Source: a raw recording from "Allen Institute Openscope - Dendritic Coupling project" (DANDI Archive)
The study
Awake head-fixed mice, free to run on a wheel, watched Gabor-patch sequences and natural movies whose learned patterns were violated in later sessions. A mesoscope recorded two depths of visual cortex at once, to ask whether coupling between apical dendrites and somata depends on how well input matches predictions.

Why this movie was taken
It is one recording of many, not chosen for its content, and may be uneventful. Male mouse 660986 (Rbp4-Cre;Camk2a-tTA;Ai93, 84 days), primary visual cortex; two-photon GCaMP6f in layer 5 pyramidal neurons, brighter when calcium rises. Left: nominal depth 18 µm, aimed at apical dendrites. Right: 359 µm, aimed at cell bodies. Bright cells can ghost at the same spot in the other panel. Clip 0 to 42.55 s, 160 frames, each averaging 3 raw frames (11.2 Hz; about 0.27 s per frame). Motion-corrected and denoised by the authors; fixed contrast set per panel, gamma 0.7; scale not recorded. Stimuli, with 1 s blanks between: 'worms' forward 0.8–9.8 s; 'flower' reversed 10.8–19.8 s; 'Touch of Evil' forward then reversed 20.8–29.8 s; 'flower' forward then reversed 30.8–39.8 s; 'Touch of Evil' forward from 40.8 s. Running was 0–2 cm/s.

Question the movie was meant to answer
How does activity in the dendritic and somatic planes behave, separately and together, during forward and reversed movies?

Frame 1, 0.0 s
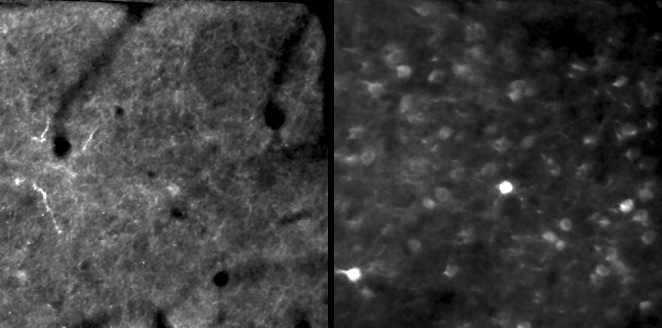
Layer 5 pyramidal neurons span the cortical depth, with somata and basal dendrites below and an apical trunk that branches into a tuft in layer 1. In other work, somata are driven mainly by feedforward and local input, while tufts also receive long-range feedback that may carry predictions. Back-propagating action potentials can bring calcium into the tuft, and strong tuft input can trigger dendritic calcium spikes that promote somatic bursts. The experiment asks whether this exchange changes when a movie runs forward or reversed; GCaMP6f reports calcium, a slow proxy for spikes and dendritic events.

The first movie has not begun, so this is a pre-stimulus state. In the superficial plane, the tufts form a dense, dim mesh of fine processes, interrupted by unlabelled blood vessels. A few short branches stand out near one vessel, probably carrying elevated calcium, though one frame cannot exclude high indicator expression. In the deep plane, most somata are dim, several as rings because GCaMP is largely excluded from the nucleus. Two or three are far brighter; the brightest is filled throughout, so it may be firing strongly or overloaded with indicator. Nothing yet links a particular branch to a particular soma.

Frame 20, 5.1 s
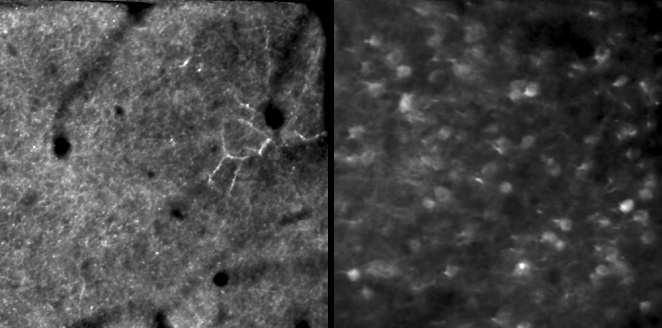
Activity passes from one small set of layer 5 neurons to another, in brief, sparse events rather than a population-wide response to 'worms' onset. The branches lit at the start are dim by 0.8 s, and the brightest soma fades over a few seconds to a modest disc. Both had raised calcium, so high expression alone, left open earlier, is not the explanation. The second bright soma fires again at 1.9–2.4 s, when one short layer 1 branch also lights; another peaks near 3.2 s, and more cells follow at 4.3–4.8 s. By 5.1 s a compact spot, perhaps an apical trunk crossing the plane, has brightened.

The clearest dendritic event is also at 5.1 s: many connected branches beside a vessel light together within one frame, having been dim at 4.8 s. Such spread suggests a tuft-wide event in one neuron, probably a dendritic calcium spike or back-propagating action potentials, rather than local synaptic input. Its branching shape, with no matching bright soma below, argues against a ghost. Somata brighten at about the same time, but none can be traced to this tuft, and one presentation cannot show that the movie drove it.

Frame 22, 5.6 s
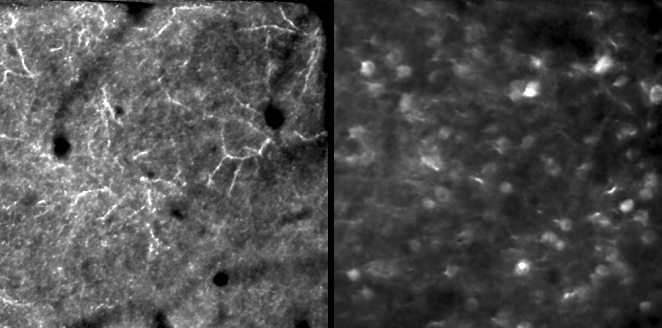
Many layer 5 neurons now join in nearly synchronous activity, a change from the sparse, one-after-another events so far. The tuft that fired first is still lit, and at 5.4 s faint segments of other tufts appear across the superficial plane. By 5.6 s these are bright, branching arbors, too widely scattered to belong to one cell. Vessels and the first tuft keep their outlines, so rising calcium explains this better than a focus shift.

Deep in the cortex, several somata and a few short neurites brighten over the same half second, while most cells barely change. The two compartments therefore rise together in a subset of neurons, as expected if somatic bursts back-propagate into tufts, or if shared tuft input triggers dendritic spikes that promote bursts. Frames this long cannot show which came first. The event falls mid-movie with little running, so a particular image in 'worms', an arousal change or internally generated activity could each have recruited these cells.

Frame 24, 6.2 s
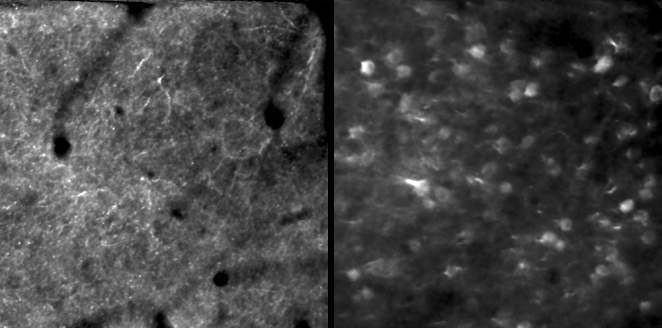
The shared event is ending: the tufts that lit together lose their calcium together, and the network returns to recruiting small sets of cells in turn. The branching arbors are visibly weaker at 5.9 s and mostly faint traces by 6.2 s. A decline over about half a second fits calcium clearance and GCaMP6f decay after a brief burst or dendritic spike, rather than sustained tuft input.

Somata are less uniform. Two that were bright at 5.6 s fade, while another stays bright, suggesting continued firing or slower clearance. New cells join as the tufts dim: by 6.2 s a previously inconspicuous soma and its thick process, probably a proximal dendrite, are strongly lit, and a second soma brightens elsewhere. In layer 1, a few new branches appear at 5.9 s and persist, so some dendrites are active outside the main event. None can be traced to these somata, so this staggering does not show uncoupling within a neuron.

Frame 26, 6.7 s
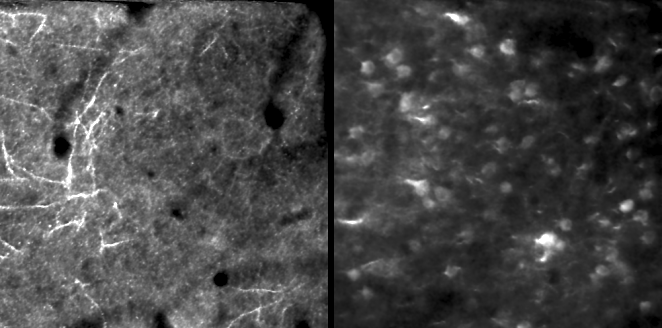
A second wave of tuft activity begins within half a second of the first one fading, this time with a strong local focus. Around one vessel, dendrites that were dim at 6.2 s light along long stretches at 6.4 s, and by 6.7 s they are much brighter and joined by further branches. Calcium still rising at 6.7 s suggests a burst or prolonged dendritic spike rather than one isolated action potential. Many segments rise together with no front moving along them, so the direction of spread is unresolved. Separate branches also light far from this cluster, so probably more than one neuron takes part, while much of layer 1 stays quiet.

The small branches that outlasted the first event have faded. Below, the soma with the thick process dims as a cell cluster, another soma and several neurites brighten. Both depths are again active together, but different cells may be responsible. With 'worms' still playing, the recurrence does not reveal the trigger.

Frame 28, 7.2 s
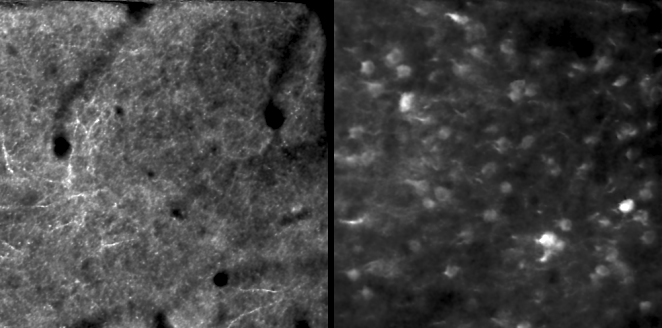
The second tuft wave ends as a unit, while several somata stay active or become more so. The dendrites around the vessel hold most of their calcium at 7.0 s, then drop sharply by 7.2 s, and the scattered branches elsewhere in layer 1 fade over the same interval. With no retreating front, this shared decline fits a brief, tuft-wide event whose drive has stopped, followed by clearance and GCaMP6f decay. The thicker stretches and one branch at the edge of the field remain visible longest, probably because they started brighter or, with more volume per membrane area, clear calcium more slowly.

In the deep plane, two somata that were moderate at 6.7 s brighten at 7.0 s and remain bright at 7.2 s, and a neighbouring cluster stays strong, while other cells and a neurite dim. Somatic calcium therefore rises here as visible tuft calcium falls. These somata may belong to tufts that are silent or out of view, so this does not demonstrate decoupling within a cell.

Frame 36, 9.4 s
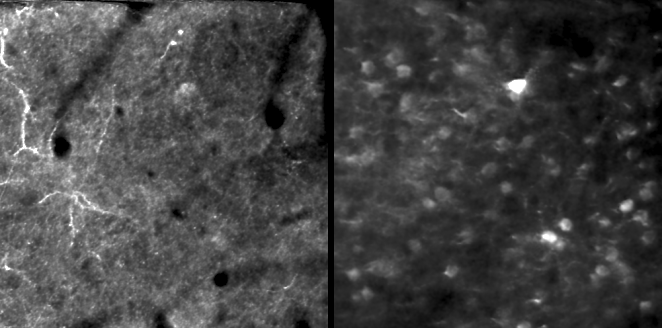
The tufts fall nearly silent for more than a second while single somata keep taking turns, then both depths become active again near the end of 'worms'. By 7.5 s layer 1 is almost uniform, and only a few short branches light around 8.0 s. Below, one soma peaks near 8.0–8.3 s and another at 8.3–8.6 s, so somatic firing probably continues without a visible tuft-wide event, although their own tufts may be out of view.

Long branches light in layer 1 at 8.8 s, with little new below except one compact site. A soma in a small cluster follows at 9.1 s, brightening around its dark nucleus as a new forked dendrite lights near one vessel; by 9.4 s that soma is bright throughout, suggesting a strong burst. The first branches are then fading, the forked dendrite intensifies and a radiating arbor appears below the vessel, so probably several neurons are recruited in sequence. The round, diffuse patch in layer 1 matches the bright soma's position and is probably its ghost. The lit arbors do not match it, but cannot be assigned to that cell.

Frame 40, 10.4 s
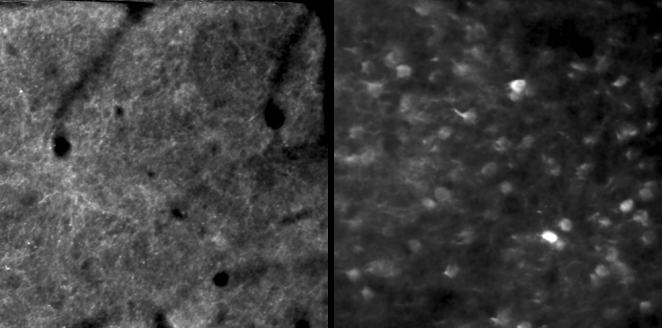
The third tuft wave peaks just before 'worms' ends, then collapses within about half a second, while one soma keeps its calcium high. From 9.4 to 9.6 s the arbor below the vessel brightens along all its radiating branches, and finer branches join. Because these appear to converge on one point, they probably belong to a single tuft near where its trunk divides, undergoing a dendritic spike or invaded by a somatic burst. Near the vessel, one long branch fades as an adjoining one lights, supporting staggered recruitment of overlapping neurons.

The arbor is still bright at 9.9 s, faint at 10.2 s and nearly gone at 10.4 s. This decline spans the movie's end, but earlier waves ended similarly mid-movie, so it need not be an offset response. Below, the soma with a process peaks near 9.9 s and fades with the tufts, and the earlier burst cell dims more slowly. The other bright soma persists into the blank, suggesting firing that outlasts the stimulus or slow clearance.

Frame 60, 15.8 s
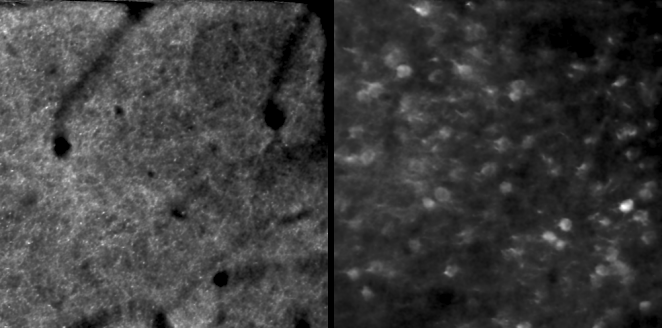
Layer 5 returns to sparse firing as reversed 'flower' begins, then several somata and layer 1 dendrites join in a small joint event. The two somata still bright in the blank fade by 11.2 s, and the brighter one keeps falling until about 12.3 s. This smooth decline favours slow clearance after strong bursts over continued firing through the blank. No broad response follows movie onset; one thin layer 1 branch lights alone at 11.5–12.0 s.

At 13.9 s two distant somata are strongly lit, one with its proximal dendrite, while layer 1 is still almost dark. One frame later, at 14.2 s, long branches light around a vessel and toward the field's edge; they peak at 14.5 s, as a third soma joins, and are nearly gone by 15.0 s. Somatic calcium therefore leads the visible dendrites here, as expected if bursts back-propagate, though different neurons may be involved and no trunk connects them. A few short branches light at 15.0–15.3 s and are dark by 15.8 s, when another soma brightens near the field's edge. One of the first two somata is dim by 15.0 s, while the other stays raised at 15.8 s.

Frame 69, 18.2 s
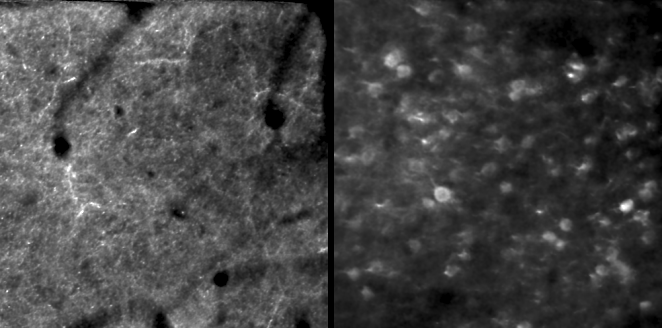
Layer 5 neurons fire first in a mostly somatic group, then about a second later in a second group that includes scattered tufts, the second joint event of reversed 'flower' and the broader one. One soma brightens at 16.6 s, and at 17.1 s three others light, including one with a tapering dendrite. Layer 1 then shows only one small arbor near the field's edge, faint by 17.4 s. By 17.7 s most of these cells have dimmed, consistent with brief bursts.

Branches light below and beside the vessels and far across layer 1 at 17.9 s, probably in several neurons, and more join at 18.2 s. In the deep plane a few compact neurites, perhaps dendrites of cells outside the plane, are up at 17.9 s, but the new somata, including a ring-shaped one with a thin process, mostly rise at 18.2 s. Visible dendrites thus lead by about a frame. This could mean that tuft input promotes the bursts, but dendritic calcium rises faster than somatic calcium, and cell identity is unresolved. Both movie directions have now included joint events mid-presentation, so neither direction is required. The soma near the edge stays bright to 17.7 s, suggesting repeated firing.

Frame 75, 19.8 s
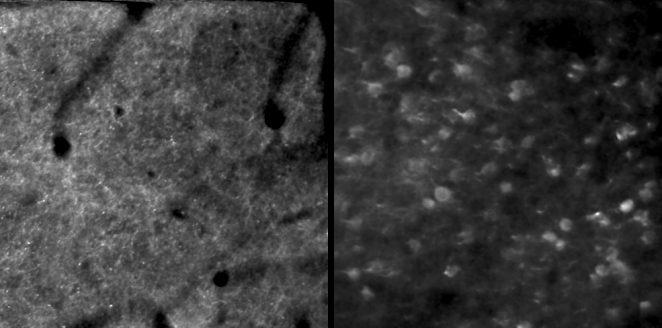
Layer 5 finishes one joint event and produces another within a second, and in both, visible tuft calcium peaks about one frame before much of the somatic calcium. After 18.2 s the branches beside the vessels fade and are nearly gone by 18.7 s, whereas the ring-shaped soma peaks at 18.5 s, its nucleus filling in as in a strong burst, then declines. At 19.3 s a compact arbor lights around a small vessel, with separate short branches elsewhere; it weakens by 19.5 s as several somata peak, and is dark by 19.8 s.

Two adjoining somata lie almost beneath the new arbor. The one with a tapering process peaks at 19.5 s, but it burst more strongly at 9.6–9.9 s without this arbor; its neighbour peaks with the arbor at 19.3 s. No trunk connects either. The lag could mean that tuft spikes promote bursts, but calcium rises and decays more slowly in somata than in dendrites of V1 layer 5 cells (PMC6974354), different neurons may be involved, and the order was the reverse at 13.9–14.5 s. The tufts go dark around the end of reversed 'flower', but the decline began earlier, so it is probably not an offset response.

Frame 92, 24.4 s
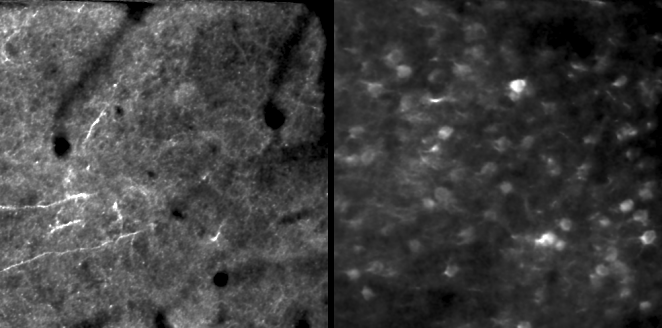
Layer 5 stays nearly silent through the blank and the first seconds of 'Touch of Evil', then both depths become active together from 23.8 s. The last bursting somata fade by 20.6 s, and again no population response follows movie onset. At 21.9 s two somata brighten modestly and return near baseline by 22.7 s, with no large arbor lit above, consistent with weak firing that does not visibly engage the tufts in view.

At 23.8 s one of these somata fires far more strongly, peaking at 24.1 s, alongside short basal or oblique dendrites. In the same frame dendrites light near the field's edge in layer 1, including the forked one that lit when this soma burst at 9.1 s. The pair has now fired together under two different movies, while the soma's weak event left the dendrite dark, so they may belong to one cell or be recruited together. The diffuse round patch above the soma is probably its ghost. By 24.4 s these dendrites have faded, a second cluster lights, and long, widely separated branches appear, probably from several neurons. A short forked dendrite lies almost above this cluster; its sharp form suggests real tuft calcium and a possible partner, though no trunk is visible.

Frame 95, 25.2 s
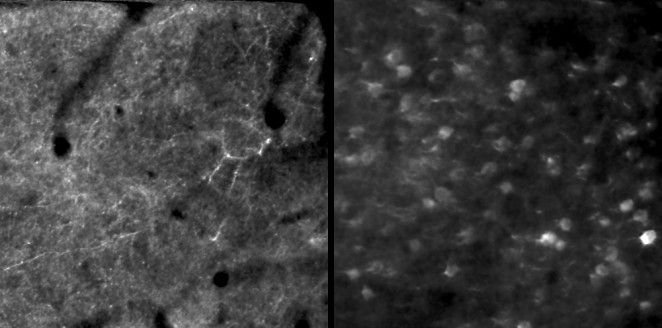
The tuft event under 'Touch of Evil' passes from one set of layer 5 neurons to another within a second. Calcium first rises further at 24.6 s, when the long branch intensifies and more dendrites near it join. Most of these drop sharply by 24.9 s, but the long branch holds its calcium one frame longer and is faint by 25.2 s, so it probably belongs to a different cell or had a stronger event. Near the vessel on the opposite side, an arbor is faint at 24.9 s and bright along several connected branches by 25.2 s. Its branches follow the same paths as the tuft that fired at 5.1 s under 'worms', so probably the same neuron fires again, more weakly, to a different movie.

Below, the brightest soma fades as a soma near the edge, already rising at 24.4 s, bursts at 24.6 s and stays bright. It precedes the arbor, but was dark when that tuft fired at 5.1 s, so it is an unlikely partner. The forked dendrite and the cluster beneath it rise and decline together, which keeps their pairing possible. A ghost does not explain the fork, since stronger firing in this cluster at 6.4–7.2 s left only a diffuse patch there.

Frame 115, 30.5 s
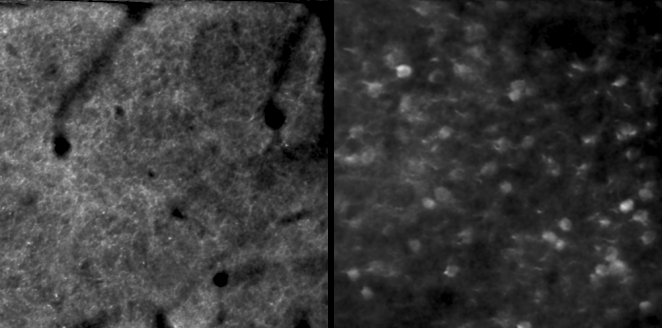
Layer 5 goes from joint tuft-and-soma activity to single somatic bursts, and then produces one more joint event near the end of 'Touch of Evil'. The arbor near the vessel and the soma at the edge lose most of their calcium by 26.0 s, as a compact deep site peaks at 25.4 s. A neighbouring soma is strongly lit at 27.0–27.3 s, with one short layer 1 branch at 27.3 s, and a compact cell near the same edge peaks at 27.6 s.

At 29.2 s two distant somata burst together, and in the same frame separate branches light across layer 1, below the vessels and near the field's edge. The branches weaken at 29.4 s and are nearly gone by 29.7 s, while both somata decline more slowly. The wide spread suggests several neurons, and simultaneous onset fits shared recruitment or back-propagation without showing which came first.

The soma lit at 27.0 s declines gradually, whereas the compact cell is dim within a second, so the first probably kept firing weakly or cleared a large calcium load slowly. The forward-to-reverse switch time is not given, so neither the quiet stretch nor the late event can be tied to direction. In the blank at 30.5 s, the two late bursts are fading.

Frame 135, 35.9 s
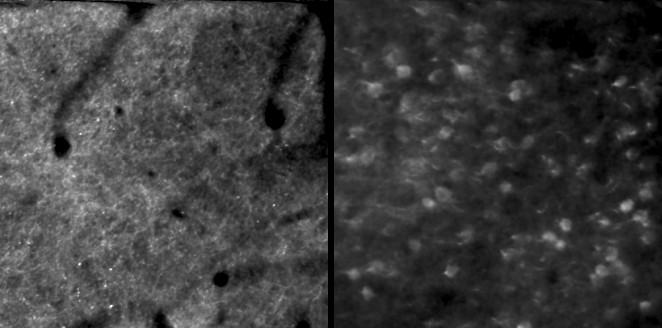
Layer 5 stays in sparse somatic firing for the first five seconds of the second 'flower' presentation, with layer 1 almost silent throughout. The two somata active before onset fade, and no population response follows the start of the movie; one compact deep site brightens at 30.8 s and is dim by 31.6 s. At 34.5 s one soma and its tapering proximal dendrite brighten within a single frame, hold for about half a second and fade from 35.1 s, consistent with a brief burst. No branch lights in layer 1 during this burst, so it engages no visible tuft here, although its own tuft may be out of view.

From about 35.6 s layer 1 instead shows scattered points, densest in one region, without connected branches. By 35.9 s there are many. These could be spines, short dendritic segments or axonal boutons of labelled layer 5 cells, so the calcium is probably local rather than tuft-wide. A few faint cells and neurites appear below at the same time, so a slight focus shift could contribute, although no lateral shift accompanies it.

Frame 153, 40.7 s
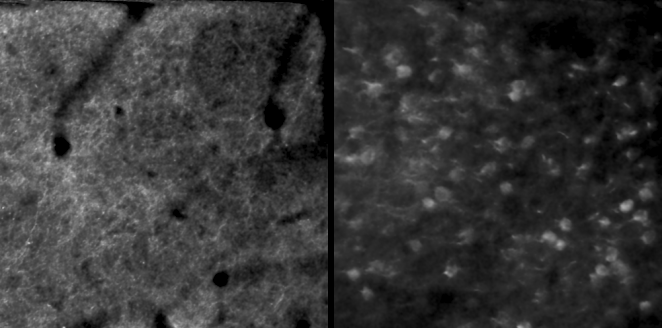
Tuft activity returns late in 'flower' as a scattered event, then as strong calcium in one long dendrite, then in a third set of branches. The points noted at 35.9 s stay in place for over a second while individual points brighten at different moments, so a momentary focus shift explains them less well than real boutons, spines or short segments. At 37.5 s separate branches light below the vessel and the compact arbor of 19.3 s lights again beside its small vessel. Below, a soma and neurites that were active in that earlier event rise too, so a mixed group of dendrites and cells recurs across two 'flower' presentations.

By 38.3 s those branches are mostly dark, while a long beaded dendrite beside the vessel begins to light. It peaks at 38.5–38.8 s, is weaker at 39.1 s and dark by 39.9 s, a time course little longer than the earlier tuft events. Two compact somatic sites and a ring-shaped soma light at 38.0–38.5 s. One site rises again slightly at 39.1 s, when a short branch appears almost above it and others light near the opposite vessel; the pairing is possible but unproven.

Both depths are quiet just after the movie ends and remain so through the blank.

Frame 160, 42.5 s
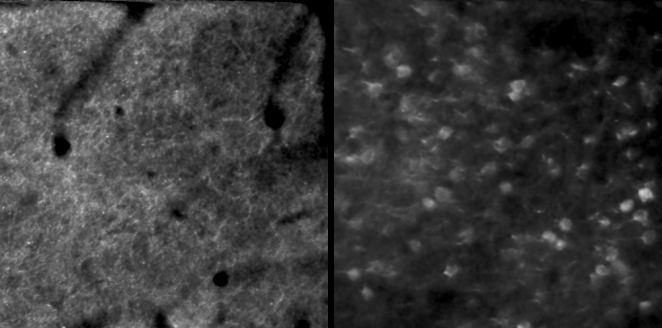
Layer 5 meets the new 'Touch of Evil' presentation as it met the earlier ones, with no population response at onset, and then a single strong somatic burst. Both depths stay near rest for about a second after the movie starts. A soma near the field's edge is only slightly raised at 42.0 s, becomes the brightest cell by 42.3 s, and is already dimmer at 42.5 s, consistent with a brief burst. One cell of a close pair elsewhere rises more modestly from 42.0 s.

In layer 1, a short dendritic stretch beside a vessel brightens at 42.0–42.3 s and fades by 42.5 s, without a connected arbor. It lies well away from the position of the bursting soma, so it is neither its ghost nor a demonstrated part of its tuft. It could be local dendritic calcium, but events confined to one branch are rare in the tufts of V1 layer 5 cells (under 3% of transients; PMC6974354), so it may well be the in-plane part of a wider event. The clip ends here, so whether a joint tuft wave follows is unknown.

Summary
Layer 5 pyramidal neurons combine input near the soma with input to the apical tuft; other work shows that back-propagating spikes or dendritic spikes can raise calcium in the tuft. Here, sparse somatic bursts, handed from cell to cell, were interrupted by brief joint events in which tufts and a subset of somata became active. 'Worms' contained three tuft waves (5.1–5.9, 6.4–7.0 and 8.8–9.9 s), each collapsing within about half a second. Reversed 'flower' had joint events at 13.9–14.7, 17.9–18.5 and 19.3–19.5 s. During 'Touch of Evil', recruitment passed between tufts at 23.8–25.2 s, single somatic bursts followed, and another joint event came at 29.2 s. The second 'flower' presentation brought scattered points in layer 1 from about 35.6 s, branches at 37.5 s and one long active dendrite at 38.3–39.1 s. No movie onset evoked a population response. Rapid shared decay fits brief spikes or bursts, while slow somatic tails suggest continued weak firing or slow clearance.

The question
The movie answers this partly. The two planes are mostly active together: lit area in layer 1 and in the somatic plane rises and falls in step, best matched with no delay (r about 0.8). Somatic bursts can also occur without a visible tuft event, as at 8.0–8.6 and 34.5 s, and layer 1 can be relatively more active, as at 37.5 s. This fits the high but asymmetric coupling reported in single V1 layer 5 cells, where many somatic events fail to reach the tuft (PMC6974354). Joint events occurred during forward 'worms' and reversed 'flower', so neither direction is required. It does not show whether direction changes coupling: presentations are too few, the movies differ, switch times within mixed blocks are not given, and no trunk links a tuft to its soma. Coactivity between planes is therefore not coupling within a neuron.

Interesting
First, the same dendrites returned under different movies: the tuft of 5.1 s at 25.2 s, and the forked dendrite of 9.1 s, with the same soma, at 23.8 s. The small-vessel arbor and several deep cells of 19.3 s returned together at 37.5 s, both times in 'flower'. I am confident of the repeats. They may reflect fixed cell groups or shared image content; repeats with frame-by-frame stimulus timing would tell.

Second, the largest tuft events fell in the few periods with any wheel movement. The five two-second bins at 1–2 cm/s averaged about ten times the active dendritic area of the fifteen at zero, and another clip of this mouse, motionless throughout, had almost no large tuft events. Arousal could recruit tufts, and locomotion raises tuft calcium without changing coupling in other work (PMC6974354). Confidence is low to moderate: smaller joint events occurred at zero speed, and in a clip with constant running speed did not predict tuft activity. Pupil tracking would test it.

Third, order between planes varied. Visible dendrites led much of the somatic calcium by about a frame at 17.9–18.5 and 19.3–19.5 s, somata led at 13.9–14.5 s, and both rose together at 23.8 and 29.2 s. Faster dendritic kinetics and different cells can explain this, so no causal direction follows; faster imaging of traced single neurons, with tuft inhibition, would help.

